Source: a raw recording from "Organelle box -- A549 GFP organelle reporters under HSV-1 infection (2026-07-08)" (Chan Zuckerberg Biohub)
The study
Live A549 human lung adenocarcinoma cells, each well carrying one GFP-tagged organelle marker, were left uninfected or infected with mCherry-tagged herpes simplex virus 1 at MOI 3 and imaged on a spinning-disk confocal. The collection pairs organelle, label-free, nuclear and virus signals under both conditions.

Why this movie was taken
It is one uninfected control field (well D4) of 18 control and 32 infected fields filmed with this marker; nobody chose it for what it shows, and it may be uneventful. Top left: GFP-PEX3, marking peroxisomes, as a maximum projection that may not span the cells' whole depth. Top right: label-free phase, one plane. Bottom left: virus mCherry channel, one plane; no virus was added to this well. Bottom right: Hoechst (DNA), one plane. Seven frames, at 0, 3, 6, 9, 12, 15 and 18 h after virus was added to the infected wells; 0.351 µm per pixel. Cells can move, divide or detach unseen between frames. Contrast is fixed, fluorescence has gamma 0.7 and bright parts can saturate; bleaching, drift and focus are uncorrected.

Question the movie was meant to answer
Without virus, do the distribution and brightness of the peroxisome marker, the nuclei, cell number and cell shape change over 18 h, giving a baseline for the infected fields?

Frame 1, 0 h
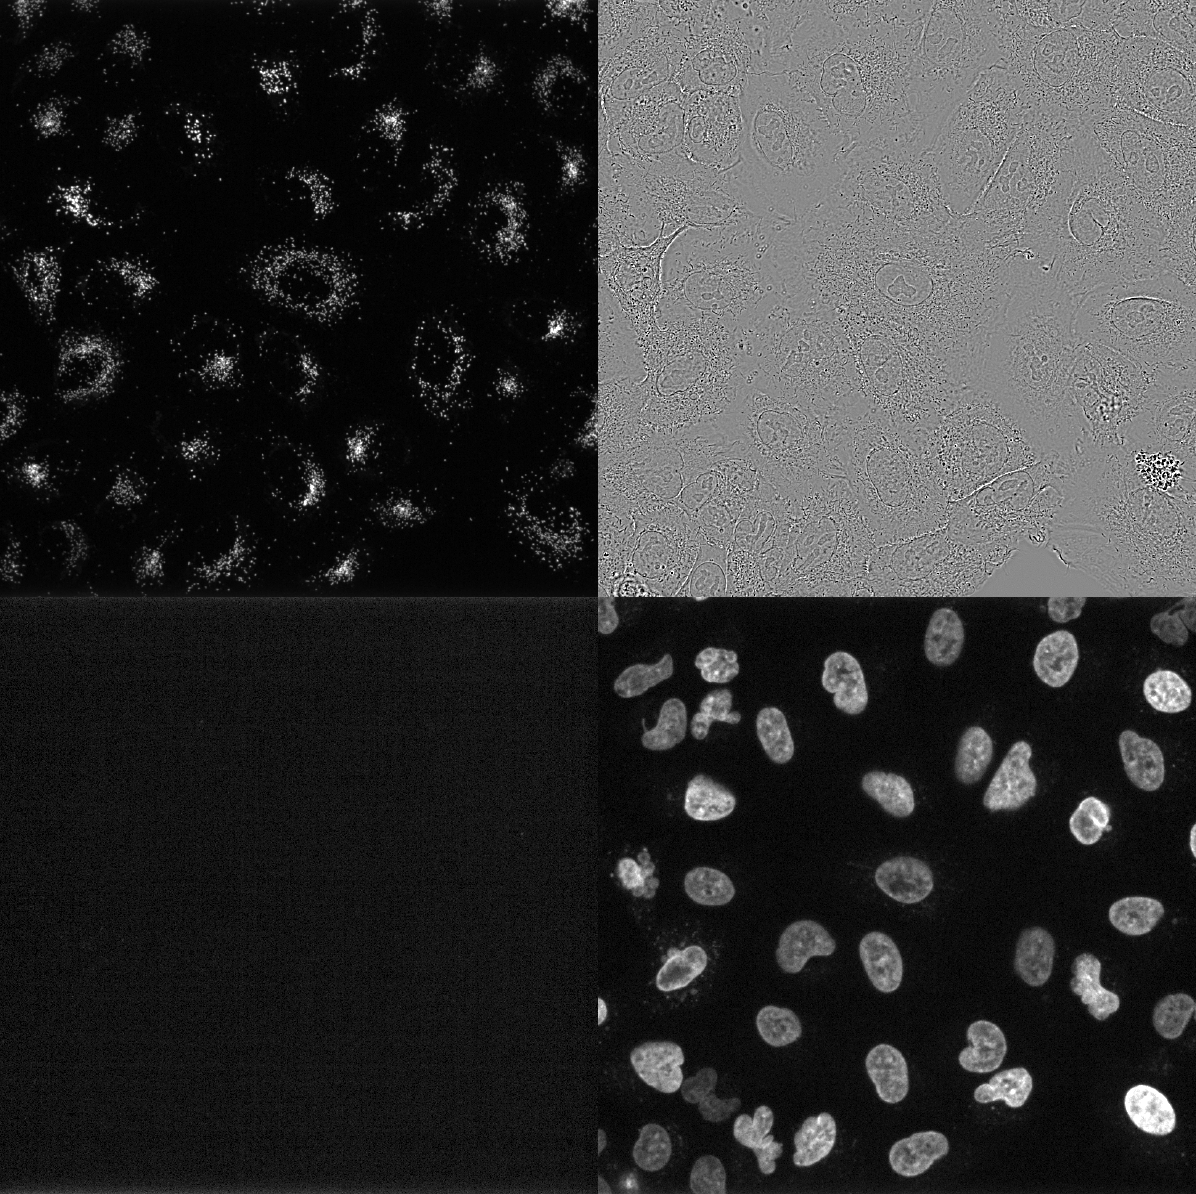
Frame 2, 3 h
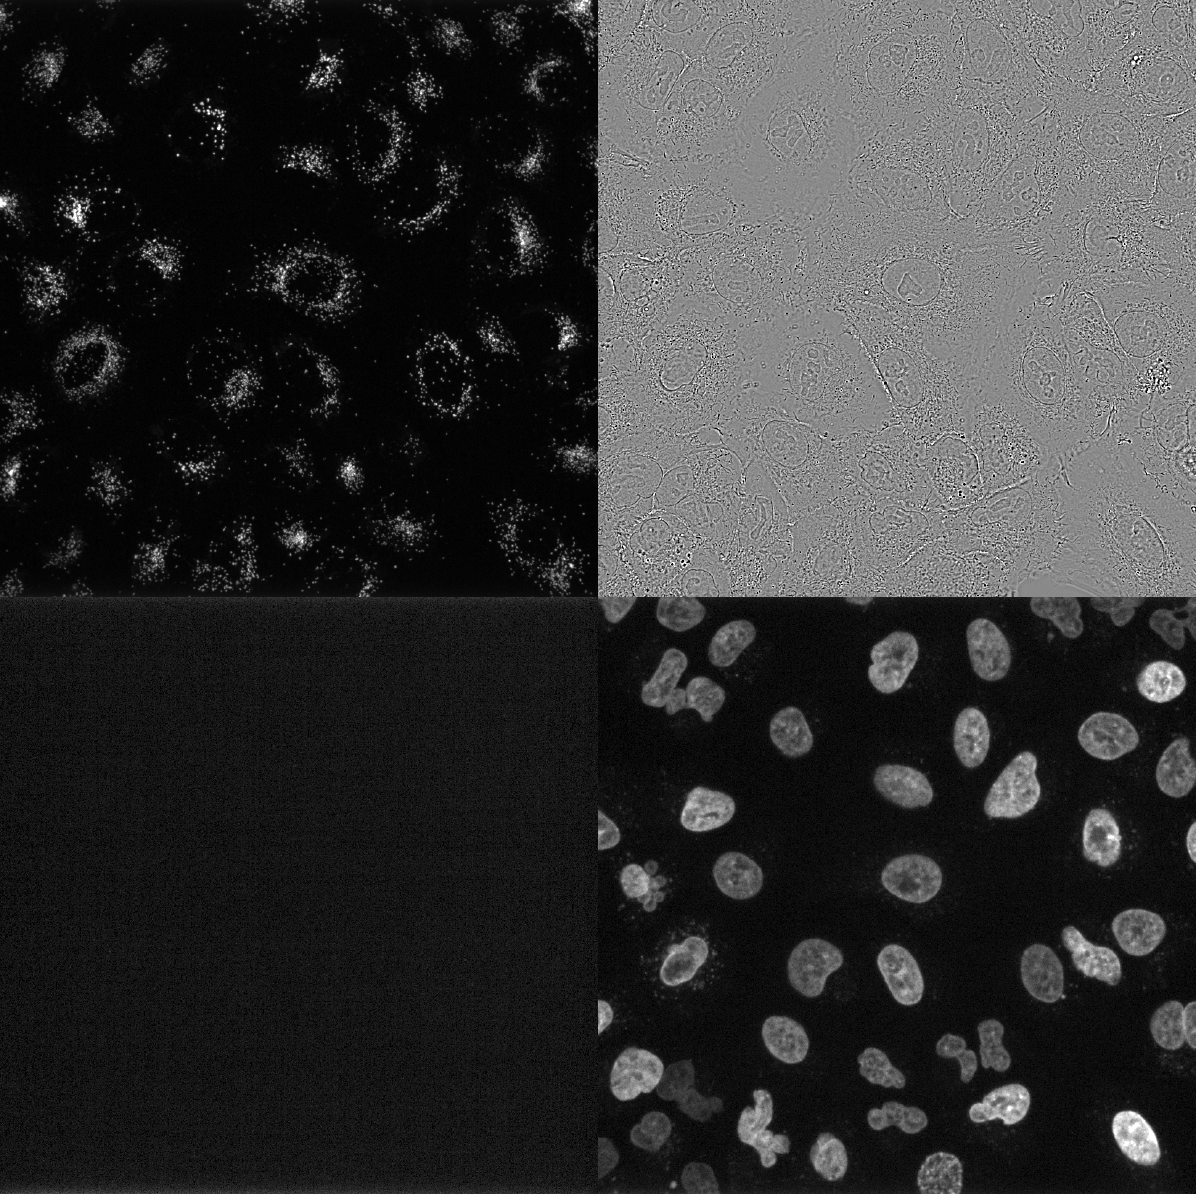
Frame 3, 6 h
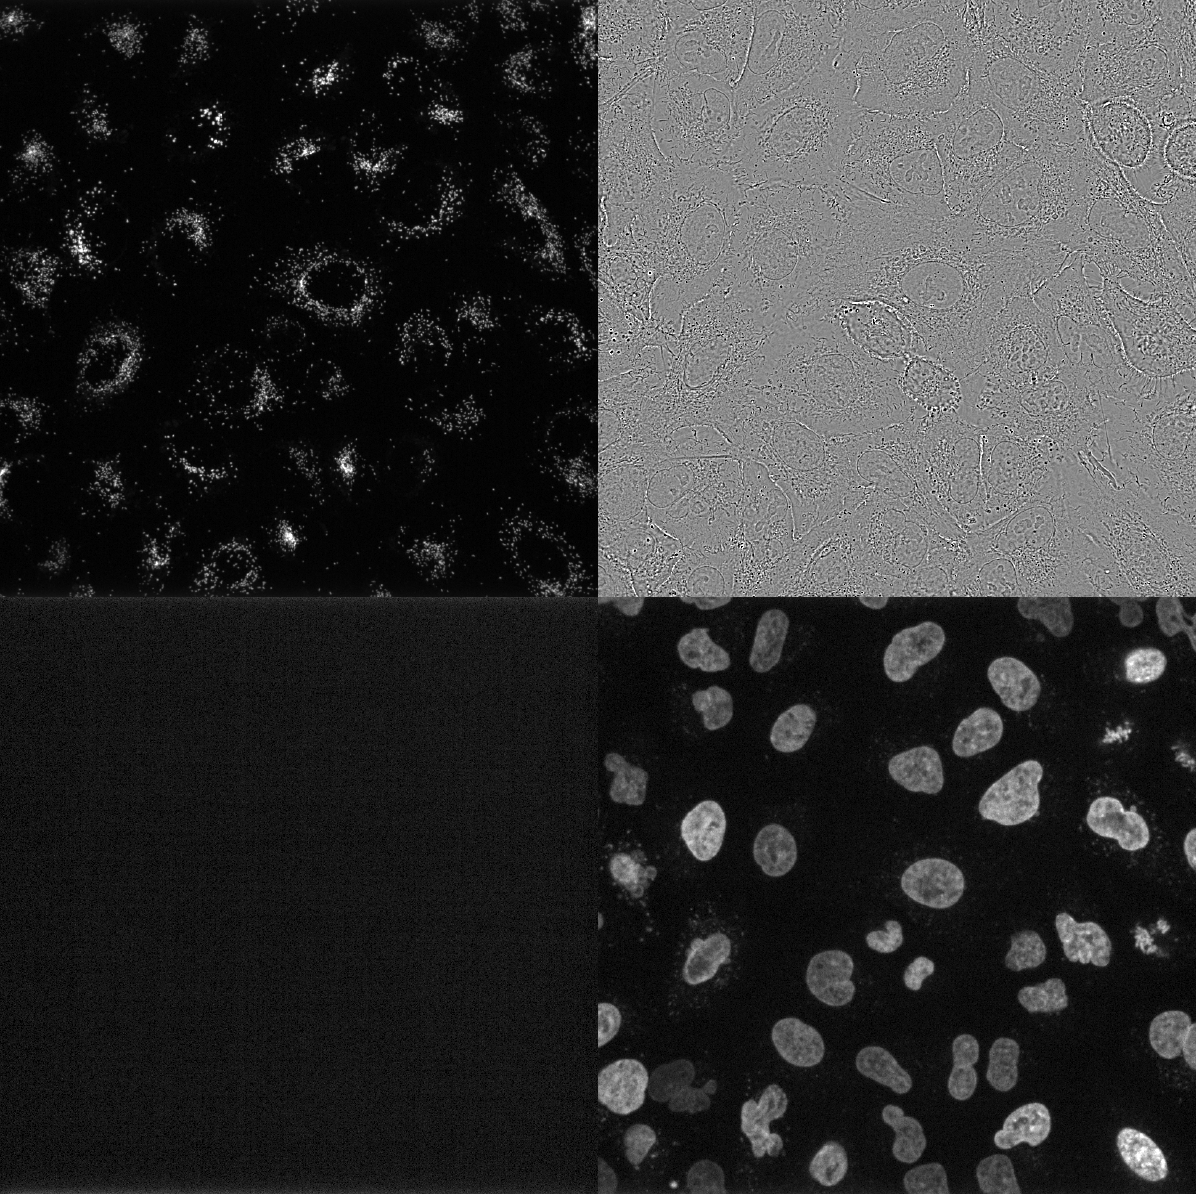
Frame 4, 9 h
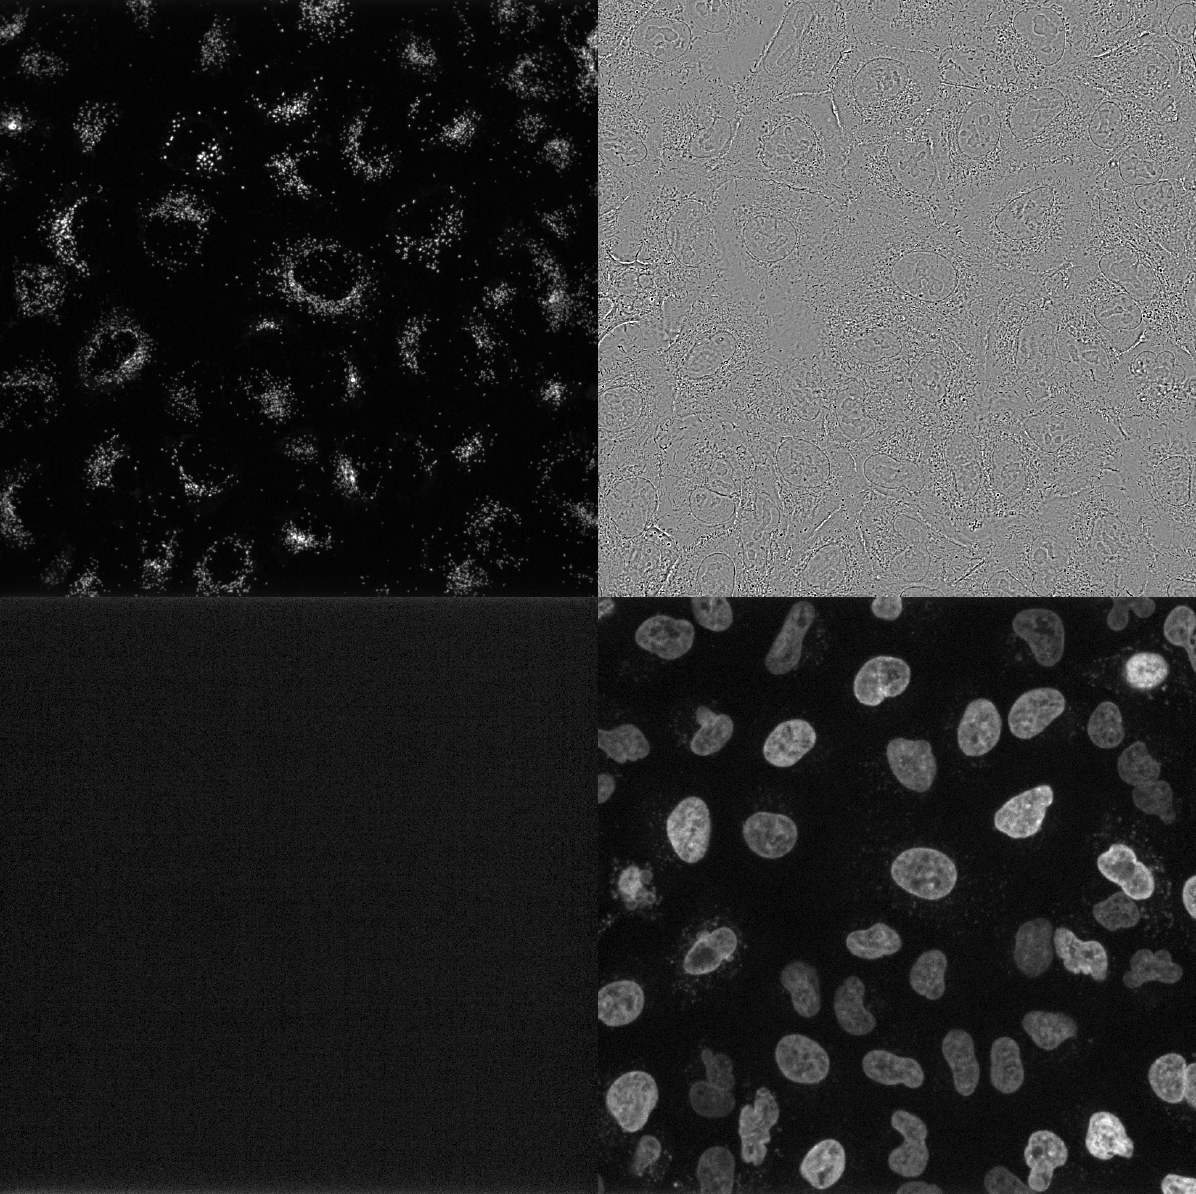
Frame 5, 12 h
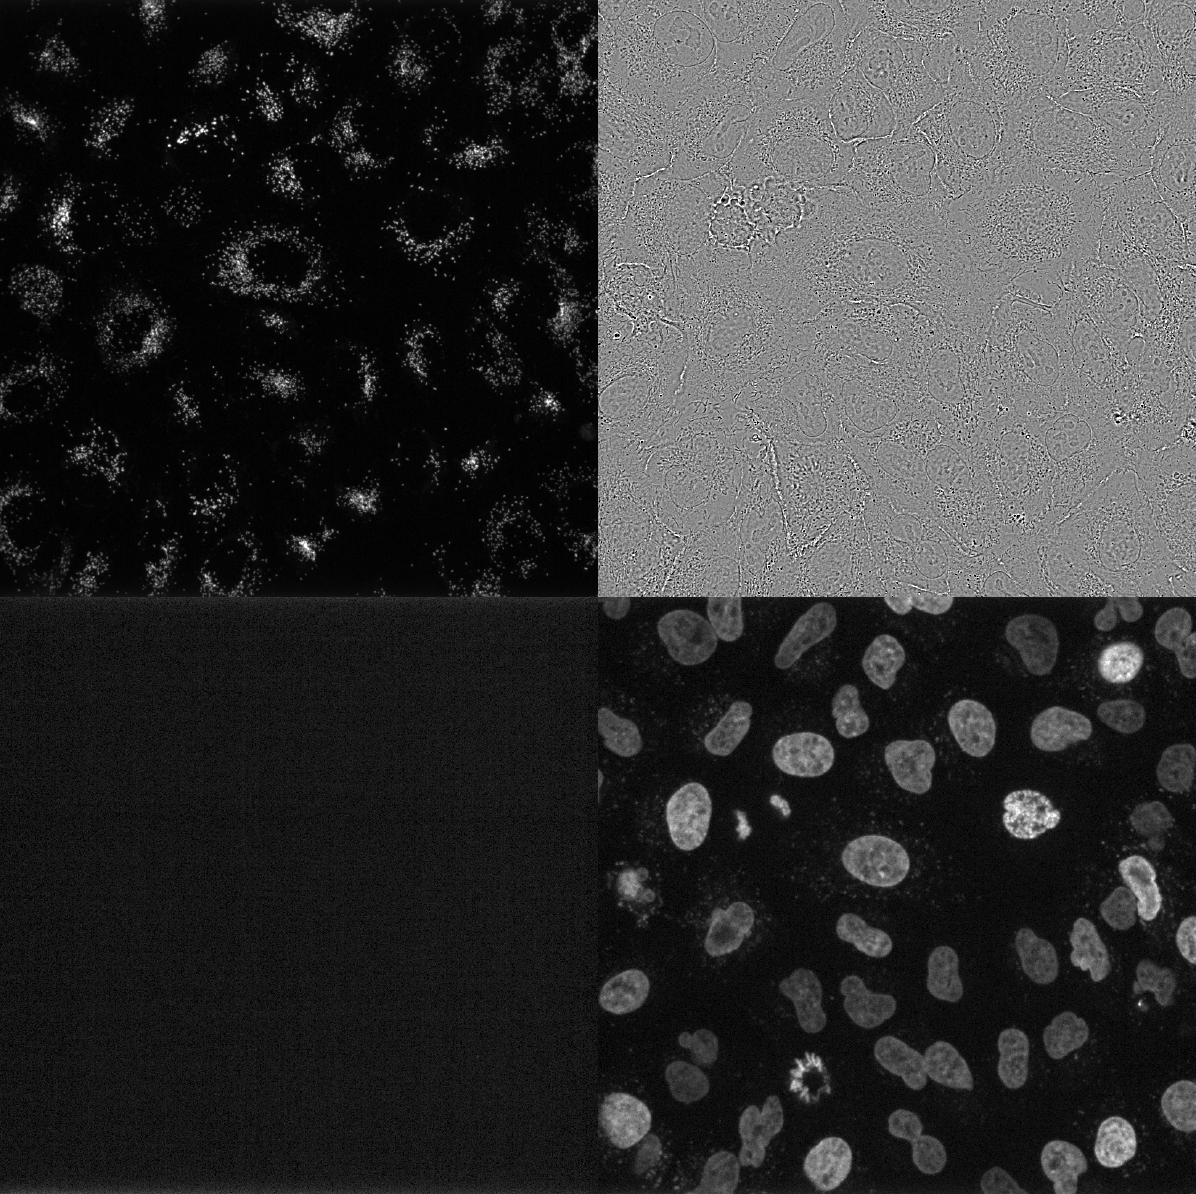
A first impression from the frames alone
One cell keeps unusually large, bright, sparse peroxisomes for 18 h without visibly dividing. Seen: this cell holds coarse, bright, well-separated puncta at every time point while its neighbours hold many fine ones, and by 15 h the puncta have gathered beside its nucleus. Its total GFP was judged ordinary, though saturation hides some signal. Established: cells with impaired peroxisome fission (DRP1, MFF or PEX11beta defects) hold fewer, larger or elongated peroxisomes. Inference: the same membrane-marker amount packed into fewer bodies fits failed fission or tethered clusters better than simple PEX3 over-expression. The alternatives are clumps below resolution, or PEX3-driven pexophagy intermediates. A stable single-cell outlier in an otherwise uniform line could be a natural fission variant, and it would skew field-level size statistics.

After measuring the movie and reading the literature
One cell with few, unusually bright peroxisome spots
One uninfected lung cell kept unusually bright peroxisome spots for about 15 h with ordinary total marker signal; its spots cannot be shown to be larger, a similar cell sits in another well, and ordinary variation between cells explains it better than failed peroxisome division.

No test of organelle size, fission or clustering is possible in these images, so the cause stays open. What can be tested is whether the cell is real, unusual, lasting and alone.

It is real. In 7 of 7 frames one undivided nucleus carries few, isolated GFP-PEX3 spots. At 0 h their median brightness is twice the field's (0.66 v 0.30 of full scale, first of 36 cells) while total GFP is ordinary (137 v median 170, rank 23). It ranks in the top 7 of 104-156 pooled control cells for 15 h, then 44 of 173. Focus or display cannot explain this beside fine-spotted neighbours.

It is not shown to be 'large'. Spots fit to 0.52-0.59 um here and 0.52-0.53 um elsewhere, about 1.5 pixels. Only the very brightest class is wider (0.64 v 0.49 um), which leaves room for larger bodies or tight groups. Human peroxisomes average about 0.1 um by STED. Clipping, gamma and projection can enlarge a bright spot on screen.

It is not alone. One of three other control fields, A4_2 in another well, holds a close match. Neither is the state simply fixed or simply reversible. The A4_2 cell goes from 47 to 99 spots without dividing, by adding dim spots (5 to 39) while keeping its bright ones (29 to 27). The target shifts the same way in dim spots (5 to 20) and bright spots (28 to 13), but its total number stays at 40 to 43. Another bright A4_2 cell stays coarse. An earlier, stronger recovery claim was partly a mask artefact and is withdrawn.

Across 118 overlapping 9 h windows of linked undivided cells, relative spot brightness mostly persists: 0.68 to 0.72, 1.01 to 1.02, 1.31 to 1.18 and, in 9 windows from 4 cells, 1.90 to 1.77. Brightness also follows total GFP (rho 0.37-0.50) but not spot number.

I therefore infer that this cell is the tail of ordinary, persistent variation in marker per spot (about 70%). Failed fission fits poorly: MFF or PEX11beta loss gives elongated peroxisomes, and these are round. PEX3 over-expression can cluster peroxisomes, yet total GFP starts ordinary and is not lost. Unresolved clusters remain possible.

The record reports nothing on this. The nearest paper opened shows that peroxisomal signal varies between single tagged U-2OS cells with the cell cycle; brightness per spot followed in one undivided cell is what is left, and it is modest. Minute-scale super-resolution with a second peroxisome marker and a lysosome marker would decide.

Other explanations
1. Fixed fission defect or heritable variant: about 7%. For: few bright spots with ordinary total; target's spot number does not rise over 18 h; brightness persists. Against: MFF loss gives hyper-elongated tubules and PEX11beta loss elongated peroxisomes, while these are round; the match in A4_2 doubled its spot count. One cell cannot show heredity.
2. Unresolved clusters of normal-sized peroxisomes: about 40% as the physical form of the spots; overlaps with the best explanation, so not additive. For: widths at the pixel limit, merging streaks at 15-18 h, wider brightest class. Against: most isolated spots are round and as narrow as others. Undecidable here.
3. GFP-PEX3 over-expression with clustering or pexophagy: about 10%. For: known effect; total GFP becomes rank 7-12 of 39-50 after 9 h; clipping hides signal. Against: rank 23/36 at 0 h; no signal loss over 18 h.
4. Autofluorescent or lysosomal GFP bodies: about 8%. For: a nucleus-free object with bright clumps in A4_4. Against: spots occupy the usual perinuclear zone for 18 h; no marker excludes it.
5. Projection, focus or display artefact: about 5% for the bright spots. Against: seven frames, fine-spotted neighbours, median peak below clipping. It could, however, have produced the apparent size (gamma, clipping, 0.351 um pixels, downsizing) and part of the count changes (maximum projection merges stacked spots; cells flatten). Frames 3 h apart cannot show division or fusion of spots.

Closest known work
Nearest: PMC10874541 (opened passages): U-2OS cells with a peroxisome tag; single-cell peroxisomal signal linked to cell cycle, biogenesis mainly in G1/S. Same: single-cell variation in a tagged human line. Left as new: brightness per spot, rather than total signal, followed over time in the same undivided cells.
PMC11166455 (opened passages): raised PEX3 promotes ubiquitylation, clustering and degradation of peroxisomes. Differs: ordinary total, no loss.
PMC12238565 (opened passages): high Pex3 clusters peroxisomes in yeast. Differs: yeast, over-expression.
PMC9377713 (opened passages): MFF-deficient fibroblasts, hyper-elongated peroxisomes. Differs: tubules.
PMC12934825 (opened passages): PEX11beta knockout, elongated peroxisomes, fewer in some cell types. Differs: knockout.
PMC4046565 (opened passages): fluctuations in peroxisome number in yeast. Differs: yeast, number.
PMC5958128 (opened passages): human peroxisomes about 98 nm by STED, so confocal spot width is not organelle size.
Not opened: PMC7262603, PMC3798195, PMC9221819.

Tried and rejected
My first measure of the A4_2 cell (31 to 96 spots, total 96 to 208) was partly a mask artefact, because its early spots lay more than 20 px from the nucleus; hand regions give 47 to 99 and total 165 to 210. My first reading, that coarse cells generally recover, failed: 9 h windows starting at 1.5 times the median or more stay high (1.90 to 1.77; fell in 6 of 9 overlapping windows from 4 cells). An A4_4 cell whose count rose 33 to 93 (checks tracks) is crowded and spreading when viewed, not coarse, so excluded. Spot number and brightness are unrelated across cells (rho 0.01-0.10), against a general 'same amount in fewer bodies' rule. Half-maximum area was too coarse. The flagging rule missed the A4_2 match, so an unflagged field does not prove absence. Main-movie cell 7 seems to divide at 9-12 h, but daughters are uncertain, so unused.

